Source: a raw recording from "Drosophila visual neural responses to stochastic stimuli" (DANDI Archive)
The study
The authors image neurons of the motion-detection circuit in the optic lobe of living fruit flies during visual stimulation. They alter ion channel expression in single cell types and ask how the timing of excitatory and inhibitory inputs to the direction-selective T4 and T5 cells relates to the speed tuning of motion detection.

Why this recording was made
It is one of many in the collection, from a female control fly with no manipulation listed; other flies carry RNAi against the potassium channel slowpoke in Tm3. The single panel shows axons of Tm3 neurons, excitatory medulla inputs to T4, with GCaMP6f (brighter when calcium rises; 930 nm excitation). The clip is an excerpt, raw frames 7121-7900 of 11368, 4 averaged per frame: 195 frames, 0 to 59.69 s, assuming 13 Hz (the series header says 3 Hz, taken to be an error). Brief events are blurred by averaging. Stored frames appear already motion-corrected; black margins and jumps can remain, and 37 raw frames were moved back. Smoothing 1 px, fixed contrast, gamma 0.9, enlarged 2x. Scale, orientation and the stimulus shown are not recorded. Horizontal stripes or uniform flicker are probably stray stimulus light. The clip was not chosen for its content and may be uneventful.

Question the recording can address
Does the calcium signal in Tm3 axons of a control fly change over this minute, and if so where and when?

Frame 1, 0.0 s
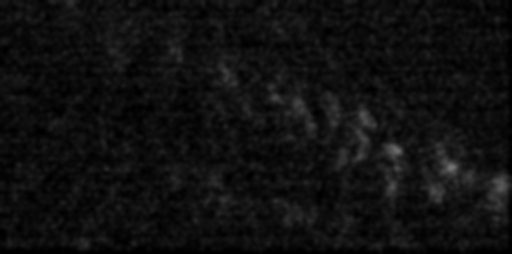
Tm3 neurons carry brightness increments through the medulla to T4. In other work, light hyperpolarises L1, and Tm3 responds with a calcium rise that depends on release from glutamatergic inhibition together with GABAergic inhibition through Rdl, distributed over several synapses [PMC6845231]. Depolarised Tm3 terminals admit calcium through voltage-gated channels and probably release acetylcholine onto T4 dendrites in medulla layer 10 [PMC5435463]. T4 compares this fast excitation with differently timed inputs from neighbouring points in space, so the rise and decay of Tm3 signals should help set speed tuning. Slowpoke, a calcium-activated potassium channel, would be expected to speed repolarisation; this control fly keeps it, giving the normal reference. GCaMP6f reports terminal calcium, though more slowly than voltage changes.

At this moment the Tm3 terminals form an oblique row of separate, elongated clumps, probably the layer 9/10 arbors in cross-section. In electron microscopy, Tm3 processes in layer 10 do not match single columns precisely [PMC5435463], so one clump need not be one column, though neighbours should still view neighbouring patches. All are dim, consistent with low resting calcium, but one frame cannot separate rest from weak activity. The terminals toward one end of the row are brighter, which could reflect activity, uneven indicator expression or a tilted focal plane. Faint signal off the row may be other Tm3 processes. Only changes over time can show which terminals respond.

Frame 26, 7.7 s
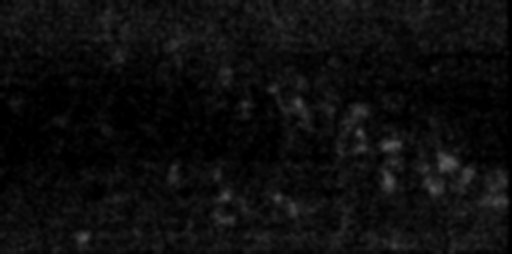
Tm3 terminals across the brighter half of the row took in calcium together within the first second. By 0.6 s the two-lobed terminal had risen more than threefold, the cluster toward the bright end had about doubled and the next terminals toward the dim end had risen too, while the background barely changed. A brightness increase shared by these visual patches would do this. The signal then fell over about three seconds, with the two-lobed terminal still near half its peak at 2.8 s; its excitation therefore probably continued in weaker form, since one brief pulse of GCaMP6f signal should have faded sooner.

Stray light suggests what the fly was seeing: fine, regular stripes until about 5 s, then broad, irregular bands, as if a steady display gave way to a fluctuating one. Near this change, at 4.9-5.2 s, the extreme bright end, the cluster and several off-row puncta brightened. The puncta about doubled, a larger gain than the background's, so the added light does not explain it and they probably responded as well. By 7.7 s the whole row had dimmed, consistent with calcium being cleared as excitation eased, but the background was darker too, so part of this is not neuronal. The far end of the row stayed dim.

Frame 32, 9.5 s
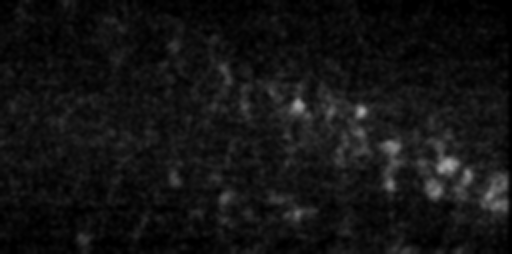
Calcium probably rose in many Tm3 terminals at nearly the same time, ending the lull seen at 7.7 s. The row was faintest at 8.0 s, when the background was darkest, then fluctuated at a low level until 9.2 s. By 9.5 s the terminals at the bright end and two compact puncta farther along the row had each gained about half again or more, while the background was no brighter, which argues against stray light. The extreme bright end had stayed flat since 8.3 s and jumped with the others; the two-lobed terminal changed least.

A rise shared across the row would fit a brightness increase covering many of these cells' visual patches, with calcium entering faster than it is cleared; a 0.3 s step is slow enough for GCaMP6f to follow. The irregular stray-light bands suggest the display was fluctuating at this time, so such brief, row-wide steps are plausible responses to it. The strongest step rests on one averaged frame, so it could also be a fluctuation too short to time.

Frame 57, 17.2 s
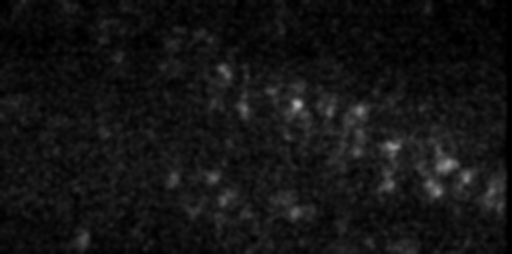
Tm3 terminals from the bright end to mid-row took in a strong, repeated burst of calcium, strongest in the two-lobed terminal. From a low at 9.8-10.2 s, its bar-shaped lobe nearer the dim end rose about fourfold to the display limit by 10.8 s; the cluster beside the extreme end doubled and the extreme end itself gained modestly. The bar peaked again at 11.4 and 12.3 s, dipping between, so calcium came in at least two or three pulses. Off-row puncta did not join in, which argues against stray light and simple refocusing.

These terminals probably received brightness increases together, so they depolarised and calcium channels opened. The burst began within about a second of the stray light returning to fine, regular stripes at 9.8 s, so a change in the display is a likely cause. A branched terminal nearer the dim end peaked later, at 12.6-13.2 s, as the bar faded. Most of the bar's signal was gone by 13.5 s, as expected when drive ends and calcium is cleared; the repeated pulses hide Tm3's own decay time and slowpoke's part in it.

When the stray light turned irregular again near 15 s, off-row puncta rose clearly by 15.7 s, and several stayed raised at 17.2 s, so these cells probably also respond to the display.

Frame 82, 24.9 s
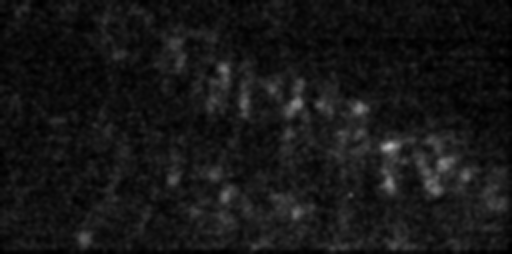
Tm3 terminals across the bright half of the row took in calcium in one abrupt, shared burst at 20.9 s. Earlier, the extreme bright end and its neighbouring cluster had risen moderately at 18.5-18.8 and 19.7 s, but the whole row then fell to a low at 20.3-20.6 s. Within the next 0.3 s the two-lobed terminal about tripled to the display limit, the cluster more than doubled, and the extreme end and terminals toward the dim end rose too. The earlier rises are therefore separate events, not the start of a wave along the row. Faint stripes show stray light, but not this local pattern.

The regular stripes had resumed at about 19.9 s, so this burst follows the change in the display by about a second, as the one at 10.8 s did. After the shared peak the terminals diverged: the cluster fell by 21.5 s and stayed low, the two-lobed terminal brightened again at 21.8-22.2 s, and the next terminal toward the dim end peaked at 23.1 s. Neighbouring patches probably stayed bright for different times, giving T4 inputs that differ between neighbours.

At 24.6 s mid-row terminals and off-row puncta rose together, more than the background, so a shared response is likely, and the recovery at 24.9 s is its remainder.

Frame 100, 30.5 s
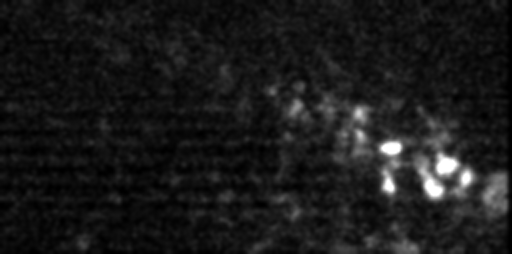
Tm3 terminals in several adjacent columns took in a strong burst of calcium together, the largest so far. Between 29.8 and 30.5 s, the two-lobed terminal and the cluster toward the bright end rose more than threefold to the display limit, the extreme-end terminal nearly tripled, and terminals just toward the dim end rose moderately; the dim end and off-row puncta stayed weak. Stray light and simple refocusing would not readily produce this graded rise. It began within 0.7 s of the regular stripes returning at about 29.8 s, the same relation to the display as the bursts near 10.8 and 20.9 s, so a visual cause is likely.

A brightness increase shared by these visual patches probably depolarised the terminals, opening calcium channels and favouring acetylcholine release onto T4.

Before this, while the stray light was irregular, the bright end was already active: the cluster and extreme-end terminal rose strongly at 27.1 and 28.9 s, with a smaller step at 28.0 s, each subsiding within a second, and the two-lobed terminal followed them weakly. These terminals probably track a fluctuating display, with different patches favoured at different moments. The row was low again by 29.5-29.8 s, so the burst starts from near rest. Its decay has not yet been seen.

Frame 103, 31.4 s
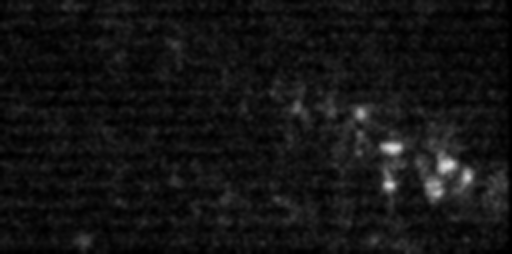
Calcium is being cleared from the Tm3 terminals after the burst, supplying the decay missing from the last note. The two-lobed terminal and its neighbours toward the bright end stayed near the display limit at 30.8 s, weakened clearly by 31.1 s and fell further by 31.4 s, though they remained well above the dim end. Their outlines stay in place and fairly sharp, so defocus is unlikely to explain most of the loss. The extreme-end terminal also faded, along with faint off-row signal, so a small focus or offset change may contribute.

The drive to these columns has probably eased: calcium channels close while pumps and buffers lower calcium, and release onto T4 should fall. Potassium currents, including slowpoke, may help repolarise the terminals, but this cannot be isolated here. The larger neighbouring lobe on the bright-end side dimmed most obviously, yet clipped peaks prevent comparison of decay rates, and GCaMP6f unbinding also slows the visible fall.

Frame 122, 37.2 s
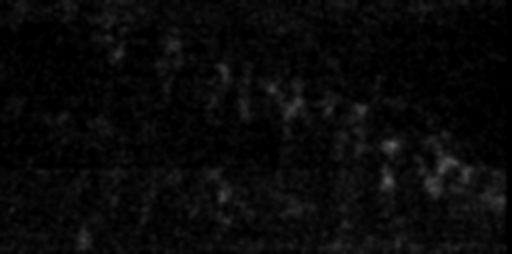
Tm3 terminals returned to low calcium after the burst, but not all together. By 31.7 s both the cluster beside the extreme bright end and the two-lobed terminal had fallen to about half their peak or less. The bar-shaped lobe then brightened again by more than half at 32.0-32.3 s, while the cluster rose only briefly at 32.0 s and was dim at 32.3 s. A second pulse of excitation probably reached the bar's visual patch more strongly than its neighbour's; uniform defocus or an offset would not favour one column this way, and slow indicator decay cannot make a signal rise. After 33.2 s the bar declined, and it was faint by 34.5 s, as calcium was cleared.

At 35.1 s, as the stray light turned irregular again, the extreme bright end, the cluster, the extreme dim-end terminal, off-row puncta and thin neurites all brightened, about twofold or more in several. The background rose too, but was back to its usual level at 35.4 s while the dim-end terminal and puncta were still high, and outlines stayed in place. A brief response shared by many Tm3 cells to the changing display is therefore likelier than a focus shift or stray light. It had gone by 36.3 s. By 37.2 s the row was quiet, with the background unusually dark.

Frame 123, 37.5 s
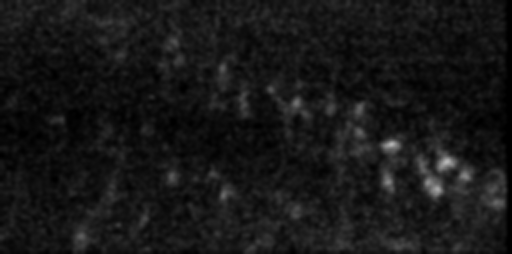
Calcium probably began to rise again across many Tm3 terminals, most strongly near the bright end. Within 0.3 s the cluster beside the extreme end went from faint to clearly bright, the bar-shaped lobe in the next column toward mid-row about doubled with it, and its lower lobe and the extreme-end terminal rose as well. These gains far exceed the lift in background, which had been unusually dark at 37.2 s, so stray light cannot account for them. A brightness increase shared by these visual patches would depolarise the terminals and open their calcium channels; the irregular stray light suggests the display was fluctuating.

Toward the dim end the gain was small and close to the background's, so no response there is secure. An off-row punctum and a thin process also became visible, but they and the terminals kept their earlier positions, so a large focus shift is unlikely. Columns rising within one averaged frame leave their order unresolved, and a single step cannot show whether the rise is sustained or brief.

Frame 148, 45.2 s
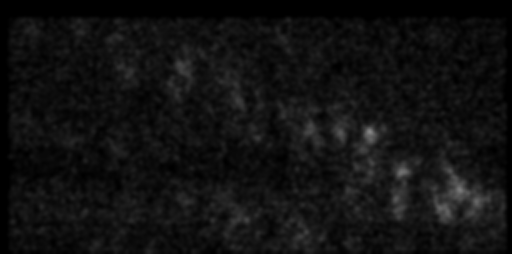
Calcium rose in the mid-row Tm3 terminals and the bright-end cluster, before movement of the brain obscured what followed. From 37.5 to 40.0 s the cluster did not hold steady: it peaked at 37.8, 39.1 and 39.7 s and dipped between, with the extreme end and the two-lobed terminal rising and falling alongside, as if many columns followed the same fluctuating display. The row was low at 40.3-40.6 s. By 40.9 s the bar-shaped lobe had reached the display limit, the cluster had also brightened clearly, and the next terminals toward mid-row rose. The bar peaked again at 42.2-42.5 s, while the cluster stayed low.

This burst followed the return of the regular stripes at about 40 s by roughly a second, as the bursts near 10.8, 20.9 and 30.5 s did, and again the two-lobed terminal outlasted the cluster. A repeated change in the display probably excites these columns together, with light in the two-lobed terminal's patch lasting longer or returning.

By 42.8 s the bar had lost its peak, but outlines also blurred and changed, and the shifting margins at 44.0 and 45.2 s point to brain movement. Calcium clearance probably contributed, but its share and time course cannot be read.

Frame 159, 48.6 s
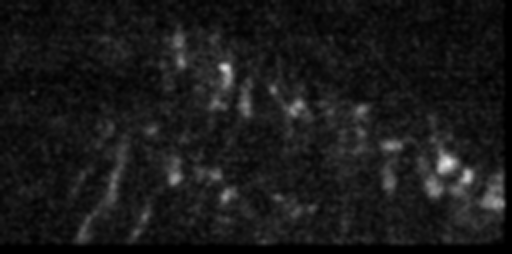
Brain movement hides the Tm3 signal for most of this interval, and a broad calcium rise probably follows as the tissue settles. From 45.2 to 47.4 s the row blurred, sharpened and shifted, nearly vanishing at 45.8 s, so brightness then says nothing secure about calcium. The fly's own muscle activity probably moved the brain. By 48.0-48.3 s the row was back close to its earlier place with much the same outlines as before the movement, and dim throughout.

Within the next 0.3 s, at 48.6 s, terminals along most of the row brightened: the cluster nearly tripled, the extreme bright end rose about fourfold, the hook-shaped terminal toward the dim end more than doubled, and thin neurites, probably Tm3 axons, came up beside the row. The two-lobed terminal gained less. The background rose too, but by less. Because the terminals keep their earlier outlines, different parts of the cells coming into view is a poor explanation, though a small residual shift in depth cannot be excluded. Brightening of arbors and their axons together is what a shared depolarisation would give. Its cause may be the fluctuating display, or a state change linked to the movement; this frame cannot tell them apart.

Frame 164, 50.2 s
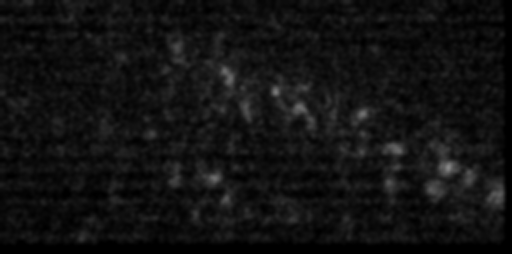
Calcium is probably being cleared from the Tm3 cells after a broad, brief rise. The bright-end cluster, the dim-end terminals and the thin neurites all peaked at 48.9 s, then faded over about a second, faster at first. By 50.2 s the cluster and the hook-shaped dim-end terminal had lost about half or more of their peak, and the neurites most of theirs. The terminals kept their outlines and almost their positions throughout, so a drift in focus is not needed to explain the loss, and the decline is within GCaMP6f's range, though a single pulse might be expected to fade somewhat sooner.

The decline was uneven between cells: one off-row punctum lost most of its signal while its neighbour lost little, and mid-row terminals, which had risen less, lost less. Different cells probably received different amounts or durations of excitation, or clear calcium at different rates. A small shift in depth after the brain movement may still contribute. No new local burst stands out by 50.2 s.

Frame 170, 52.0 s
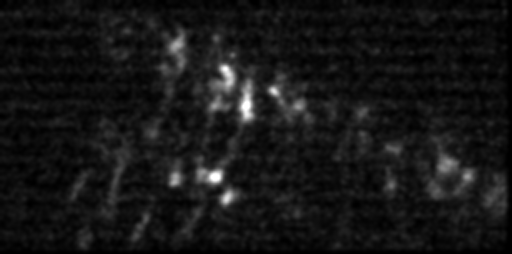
Calcium rose first in the bright-end cluster and then, strongly, in Tm3 terminals toward the dim end. By 50.8 s, about a second after the regular stripes returned, the cluster had doubled; it stayed raised to 51.7 s and was fading by 52.0 s. The two-lobed terminal, which joined every earlier burst timed to this change, barely moved. From 51.4 to 52.0 s the bar-like and hook-shaped dim-end terminals more than doubled, reaching the display limit in places, while off-row puncta and thin neurites brightened and mid-row terminals stayed low.

These dim-end structures lie where they lay, with similar outlines, through the first 42 s, when they were merely dim, and the background did not rise. Focus or stray light is therefore unlikely to be the main cause. Excitation of this group of cells fits better, since terminals and axons of one cell should brighten together. Why these columns respond now is unknown; the fly's movement may have changed its view or state.

A faint process now runs from one bright terminal toward an off-row punctum, so some puncta probably belong to the same Tm3 cells.

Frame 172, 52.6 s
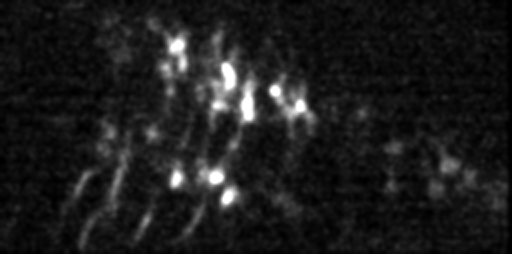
The calcium rise is spreading through the Tm3 arbors and axons at the dim end. After 52.0 s the bar-like and hook-shaped terminals grew brighter still, and by 52.6 s the extreme dim-end terminal had about doubled and the branched pair toward mid-row had joined them, its far branch mostly in the last 0.3 s. Off-row puncta and thin neurites strengthened too, while the background did not rise, so stray light is unlikely. The bright-end cluster kept fading toward its resting level over the same time.

The rise reached different terminals at different times, roughly half a second apart, although all lie in one plane and keep their outlines; neighbouring columns were probably excited in turn or to different degrees. Their release onto T4 should now be high here and low at the bright end. A small contribution from focus remains possible. Clipping hides the true size of the strongest responses.

The process between the bar-like terminal and its off-row punctum is now clearer and carries a small swelling, strengthening the case that both belong to one Tm3 cell. The puncta may be swellings or arbors in another layer, but the unrecorded orientation leaves this open.

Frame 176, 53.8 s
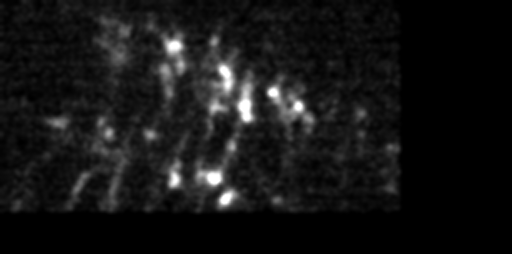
Several Tm3 cells at the dim end hold raised calcium for more than a second. Their main terminals dip slightly at 53.2 s along with the background, recover by 53.5 s, then thin a little by 53.8 s. GCaMP6f would normally have fallen well below this level within that time if excitation had ended, and the terminals' outlines hold still, so drive to these cells is probably continuing. Clipping could conceal changes within the plateau.

The active group is also widening: a new punctum beyond the dim end emerges by 53.5 s and a diffuse arbor strengthens beyond the last terminal, so excitation is probably reaching further columns. The bright-end cluster meanwhile weakens to a low level. Realignment then cuts that cluster out of view at 53.8 s, so its disappearance is not calcium clearance.

The new punctum extends a line of swellings roughly parallel to the main row, linked to it in places by thin axons. This strengthens the suggestion that the puncta are Tm3 arbors or swellings in another layer, repeated along the row.

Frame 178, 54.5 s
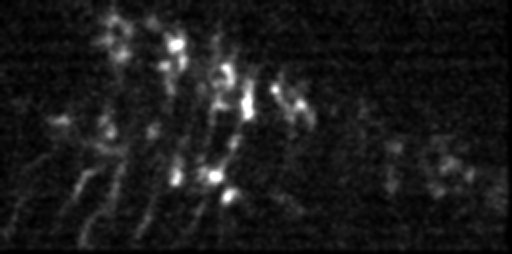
The Tm3 cells at the dim end remain active, with signs that some are beginning to lose calcium while another gains it. The diffuse arbor beyond the dim-end terminals strengthens over 0.6 s and resolves into a ring of small swellings. The branched pair toward mid-row loses signal at the same time, the hook-shaped terminal dims somewhat, and the bar-like terminal stays at the display limit in its core. The structures hold their places, so staggered excitation and clearance among neighbouring cells explain this better than tissue settling in depth, although a slight change of plane could add to the ring's sharpness.

The bright-end cluster is back in the field as faint, scattered patches whose layout matches earlier quiet moments. It is therefore probably at low calcium rather than out of focus, but the missing margin hid when it finished falling.

Several thin, roughly parallel neurites now run past the line of puncta, away from the main row, partly because more tissue is in view. Some puncta are thus probably swellings along Tm3 axons crossing another layer rather than endings, but orientation leaves that layer unidentified.

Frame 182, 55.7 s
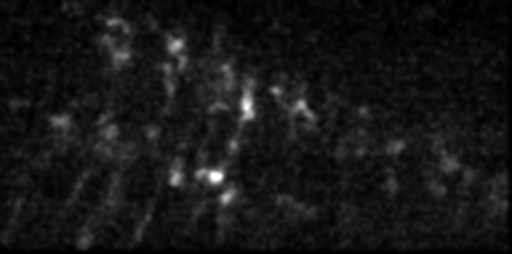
The Tm3 cells at the dim end peaked once more together and then probably lost calcium quickly, though unequally. At 55.1 s terminals, puncta, neurites and the ring of swellings strengthened, the ring most, as the stray light turned irregular; the background rose too, but by much less than the ring, so a response to the changing display is plausible. They remained clearly bright at 55.4 s. In the last 0.3 s the extreme dim-end terminal, the hook-shaped terminal, the ring and the nearer branch of the pair all fell by about half, and the faint bright-end patches weakened slightly, while the background was no darker.

The loss was uneven. The bar-like terminal and its linked punctum dimmed by little more than a tenth although the hook lies directly beside them, and outlines stayed in place. A tissue displacement large enough to halve one should have affected the other, so an end of excitation in most columns, with drive or raised calcium persisting in one cell, is the better reading. In other work GCaMP6f-type indicators unbind calcium at about 1-5 per second at 20 °C [PMC5138832], so a halving within 0.3 s is possible. The frame is slightly blurred, however, so some of the drop may be movement.

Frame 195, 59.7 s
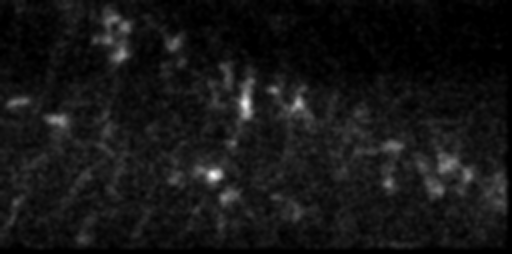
The Tm3 cells at the dim end mostly lose calcium toward the end of the clip, each on its own course. At 56.0-56.3 s thin axons, off-row puncta and the bar-like terminal recovered briefly together. The hook-shaped and extreme dim-end terminals then fell to a low level by 57.8 s, close to that of the first half-minute. The ring was nearly gone at 56.9-57.8 s and returned at 59.1 s as distinct swellings, along with two puncta beyond it, then weakened again. The branched pair rose and fell at 58.5 and 59.1 s, and the bright-end cluster recovered modestly by 58.2 s. These outlines reappear in the same places, so renewed local excitation is likelier than tissue sliding through the focal plane, though small shifts persist and single-frame rises are weak evidence. The irregular stray light suggests the display was fluctuating.

The bar-like terminal and its linked punctum declined slowly by roughly a third and ended well above their level of the first 42 s, consistent with prolonged drive or slow calcium clearance in one cell.

Overall, the best evidence for calcium changes is the bursts near 0.6, 10.8, 20.9, 30.5 and 40.9 s in the brighter half of the row, and the large dim-end response from 51.7 to 55.4 s. Slowpoke's contribution cannot be tested here.

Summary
Tm3 neurons carry brightness increments to T4. In other work, light drives Tm3 through release from glutamatergic inhibition together with GABAergic inhibition [PMC6845231]; calcium then enters its terminals, and acetylcholine probably excites T4. Here the terminals form an oblique row. In its brighter half they took in calcium in bursts near 0.6, 10.8, 20.9, 30.5 and 40.9 s, the 30.5 s burst being the largest. The two-lobed terminal and the neighbouring cluster rose together within about 0.3-0.7 s, often more than threefold and twofold respectively. The two-lobed terminal usually pulsed again after the cluster had fallen. Stray light shows why: its pattern switched about every 5 s between fine, regular stripes and irregular bands, and each burst came within about a second of the stripes' return. Between bursts, smaller rises were shared along much of the row, and off-row puncta brightened near the opposite switch (5.2, 15.7, 24.6 and 35.1 s).

From about 43 to 47.5 s, brain movement made brightness unreadable. The tissue then returned close to its earlier place. A broad rise followed at 48.6-48.9 s, and from 51.7 s the dim-end terminals, axons and off-row puncta, until then faint, rose several-fold to the display limit and stayed high until about 55.4 s, while the two-lobed terminal stayed quiet. Most then faded; the bar-like terminal and its linked punctum faded slowest.

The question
Yes. Calcium changes in these control Tm3 axons, in two main places. In the two-lobed terminal and bright-end cluster it rises about every 10 s through the first 42 s, at the times above; frames at 31.1-31.7 and 32.6-34.5 s best show the decay. At the dim end it rises from 51.7 s. There the same terminals and axons can be made out, in the same places, by averaging the first 42 s, so they were in focus but dim, and refocusing cannot be the main cause, though a small shift is not excluded. The repeated timing relative to stray light makes the first set of bursts probably visually evoked; what was shown is still unknown. Another control fly also shows large Tm3 rises, several about 10 s apart, soon after regular stripes begin. Averaging and clipping prevent measurement of response kinetics, and one control fly cannot reveal slowpoke's role.

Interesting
1. Five bursts follow the return of regular stripes, about 10 s apart, so Tm3 probably responds to a repeating display rather than to an internal rhythm. Confidence is moderate: five cycles, and the frame rate is assumed. Test by aligning traces from the whole recording to the stimulus log and repeating in darkness.

2. At 20.9, 30.5 and 40.9 s the two-lobed terminal and cluster rose together, but the two-lobed terminal then rose again while the cluster stayed low or gained little. Its patch may have been lit again, or its cells may differ in excitability or calcium clearance. The difference recurs; its cause is not known. Test with identical flashes to mapped receptive fields, unclipped fast imaging and voltage indicators.

3. After the movement the responding columns changed: the two-lobed terminal fell silent at the next return of stripes and the dim end responded instead. In other work flies move their retinas by muscle and receptive fields shift with them [PMC10103069], so the view may have changed; a behavioural state change could also raise Tm3 calcium. Confidence in either is low. Test with eye and leg tracking during imaging, a calcium-insensitive red marker and receptive-field maps before and after movement.

